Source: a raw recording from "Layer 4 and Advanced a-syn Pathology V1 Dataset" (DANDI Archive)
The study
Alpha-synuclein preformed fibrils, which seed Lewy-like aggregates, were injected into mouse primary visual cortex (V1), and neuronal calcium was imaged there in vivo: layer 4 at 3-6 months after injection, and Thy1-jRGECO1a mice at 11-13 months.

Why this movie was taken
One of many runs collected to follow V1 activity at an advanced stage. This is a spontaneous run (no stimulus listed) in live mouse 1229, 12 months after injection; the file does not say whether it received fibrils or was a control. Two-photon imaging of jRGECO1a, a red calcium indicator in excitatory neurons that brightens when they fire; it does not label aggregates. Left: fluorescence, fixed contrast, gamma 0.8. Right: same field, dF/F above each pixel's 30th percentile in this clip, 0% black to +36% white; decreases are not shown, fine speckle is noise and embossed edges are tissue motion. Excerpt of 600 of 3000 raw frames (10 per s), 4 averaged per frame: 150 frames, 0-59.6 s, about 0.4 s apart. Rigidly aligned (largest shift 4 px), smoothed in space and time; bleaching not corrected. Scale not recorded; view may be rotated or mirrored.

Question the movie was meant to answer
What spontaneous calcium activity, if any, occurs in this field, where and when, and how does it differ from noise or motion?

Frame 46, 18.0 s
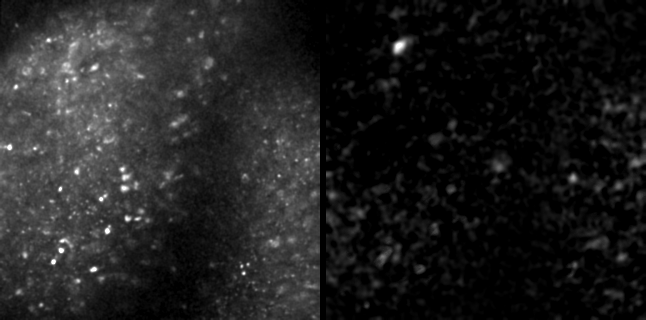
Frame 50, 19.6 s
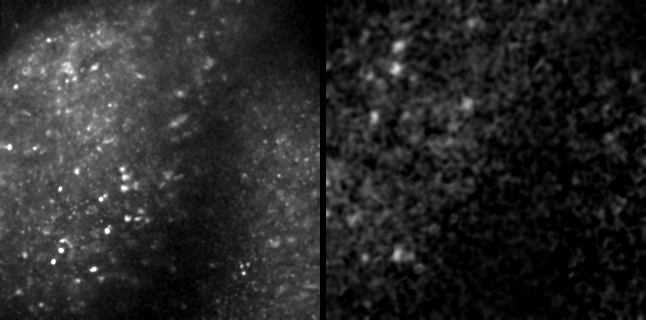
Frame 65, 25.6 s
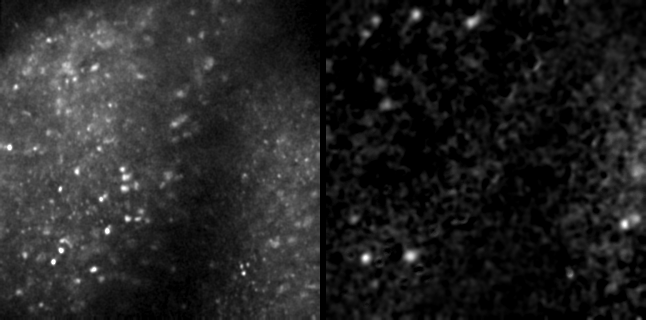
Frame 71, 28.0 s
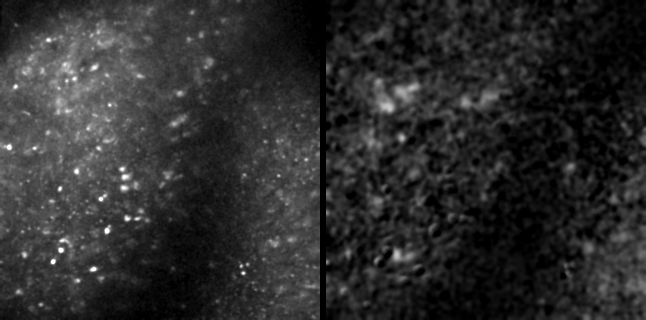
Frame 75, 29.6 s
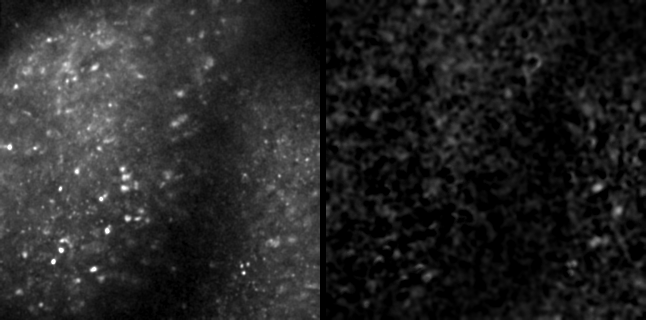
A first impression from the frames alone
One V1 neuropil territory goes silent behind a sharp oblique border while its neighbour stays active. At 26.0-27.2 s diffuse calcium signal falls across the left tissue (about 11% in the notes) while tissue beyond the border loses little. Over the minute the two sides were measured as uncorrelated, not mirrored. V1 neuropil is usually coherent over this kind of distance, so two independent compartments in one field are unexpected. The stable bright spots inside the dark territory do not dim, which argues against tilt, focus loss or blood absorption. A local down state, an area border, different depths on each side of a vessel, or altered local circuitry are all inferences.

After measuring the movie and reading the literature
Two brain zones in one view fluctuate independently
In one minute of recording from mouse visual cortex, the background calcium signal split into two zones with largely separate ups and downs, and once, for about 1.5 seconds, one zone fell by 12 percent along a slanting border while the other fell briefly and much less.

Scope first: this is one minute of one field in one mouse, with one strong event. No depth stack, retinotopy, reference channel, LFP or treatment label exists here, so the cause is untested.

Neuropil is the mesh of dendrites and axons between cell bodies, and its calcium signal in mouse V1 usually rises and falls together over a field of view. In this run it does not. In frames 66-69 the upper-left neuropil falls to 11.9% below its median and is back by frame 70, the largest excursion there of the minute.

The loss is of diffuse signal, not of light. Fifty-five bright puncta inside the dimmed zone keep their pooled excess brightness (1.000, null sd 0.016) while the neuropil around them drops to 0.896; 41 of 55 agree individually, and an imposed shadow is detected by the same test. jRGECO1a accumulates in lysosomes in these lines, so puncta are a partial inert control, their identity inferred. A small motion contribution remains possible.

During the event the border is straight, about 56 px wide and stationary. Averaged over frames without the event, covariance with the upper-left zone ends near the same line, and upper-left and right neuropil correlate at zero although each is measured with 0.97-0.99 reliability. Against a permanent border, only 1 of 8 upper-left dips traces it well, 2 weakly and 5 not, and the two sides correlated at +0.63 in the first 31 frames.

Two parts of the first reading need correction. The border does not follow the dark band; it slants through left tissue, and the lower left takes almost no part. And the neighbour is not simply active: right neuropil swings from +3.5 to -2.7% and back, and cell-like bright pixels are sparse on both sides (8th and 5th lowest of 149 windows, threshold-dependent). It looks more like a quiet moment shared very unequally than one territory silenced alone.

None of five other movies splits this way, even where tissue is equally dim. Two are from the same mouse, but their fields could not be matched to this one.

The best reading, inferred, is that the plane crosses a boundary between areas or between depths. Resting neuropil brightness halves across the zone, and layer 4 is unlabelled in most of these lines, which suits depth; nothing measured separates the two. A local down state is the main rival. The nearest paper opened reports gently decaying V1 neuropil correlation; what is left as new is a step rather than a decay, in a single field. Averaging and smoothing could stretch the event but not make a one-sided drop.

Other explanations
1) Shadow, laser/PMT change, blood absorption or focus loss: <0.05. Predicts puncta near 0.89; pooled 1.000, null 0.960-1.034, and the test finds an imposed shadow. Against this exclusion: the per-spot median is 0.986 and 14 of 55 lie nearer 0.896; puncta identity as inert is inferred. Image match 0.961-0.978 (5th percentile 0.94), shifts at most about 0.5 px. UL does correlate weakly with x-shift (r=-0.30), and 19 other frames with x-shift >0.25 px average -1.7% (lowest -6.4%) in UL, so a small motion share is not excluded.
2) Local down/OFF state in uniform V1: about 0.2. For: recovery in 1.6 s, one strong event, few cell-like bright pixels. Against: right side also quiet; zero UL-right correlation without the event. No LFP.
3) Travelling wave or spreading depression: <0.03; front static.
4) Fibril-altered or injection-damaged circuit: about 0.08; treatment unknown, one field, absent in two other movies of this mouse.
5) Noise or dim tissue simulating independence: <0.03.

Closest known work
Nearest: PMC5519560 (opened passages): V1 L2/3 neuropil noise correlations, coherent to at least 200 um, dropping about 11% at 200 um, lower in quiet wakefulness than light anaesthesia. Same: neuropil correlation by distance in V1. Differs: smooth decay, no border. Left as new: zero average correlation between two zones in one field with a step-like event. Scale here unknown, so distances cannot be matched.
PMC5955878 (opened passages): neuropil patches and most V1 cells suppressed during absence seizures in stargazer mice, with reduced synchrony. Differs: seizure mutant, EEG, no spatial border in the passages read.
PMC8643497 (opened passages): striatal fibrils, S1 L2/3; more activity and more synchrony on whisking. Differs: region, cells not neuropil, opposite direction to a split.
PMC6181368 (opened passages): Thy1-jRGECO1a lines; L5 brighter than L2/3, L4 unlabelled in all but one line, lysosomal accumulation. Supports the depth reading and the use of puncta as control.
PMC4686423 (not opened; abstract): thalamic reticular drive gives slow waves in a spatially restricted cortical region.
PMC7888605 (not opened; abstract): mouse visual areas tested for separability by responses.

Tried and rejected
Multiplicative dimming, tested with puncta and with an imposed shadow as positive control (rejected). Motion and focus: quadrant registration, image match, shift-matched frames (insufficient). Noise dilution and dim tissue (rejected). Travelling front (rejected). Single-event effect: with frames 63-74 removed the zero correlation remains, but individual smaller dips mostly do not show the border. Alternating coherent/mirrored states: not significant. My first claim that cell-like pixels hit the bottom of their range on both sides was weakened by a threshold check. A first unweighted puncta test was too noisy (sem 0.16) and was replaced. Field matching to other runs failed. Lag search: r at most 0.25 at 6 frames, null sd 0.11; not pursued.
Processing: the movie has rigid alignment, 4-frame averaging, 1-2-1 temporal and 0.8 px spatial smoothing and 8-bit gamma display, inverted here with the stated constants. None is spatially selective, so none can make an oblique one-sided drop; smoothing can stretch the 1.6 s duration and soften the border. The dF/F panel's clipping exaggerates 'silence'; it was not used for measurement. The excerpt is 20% of the run.

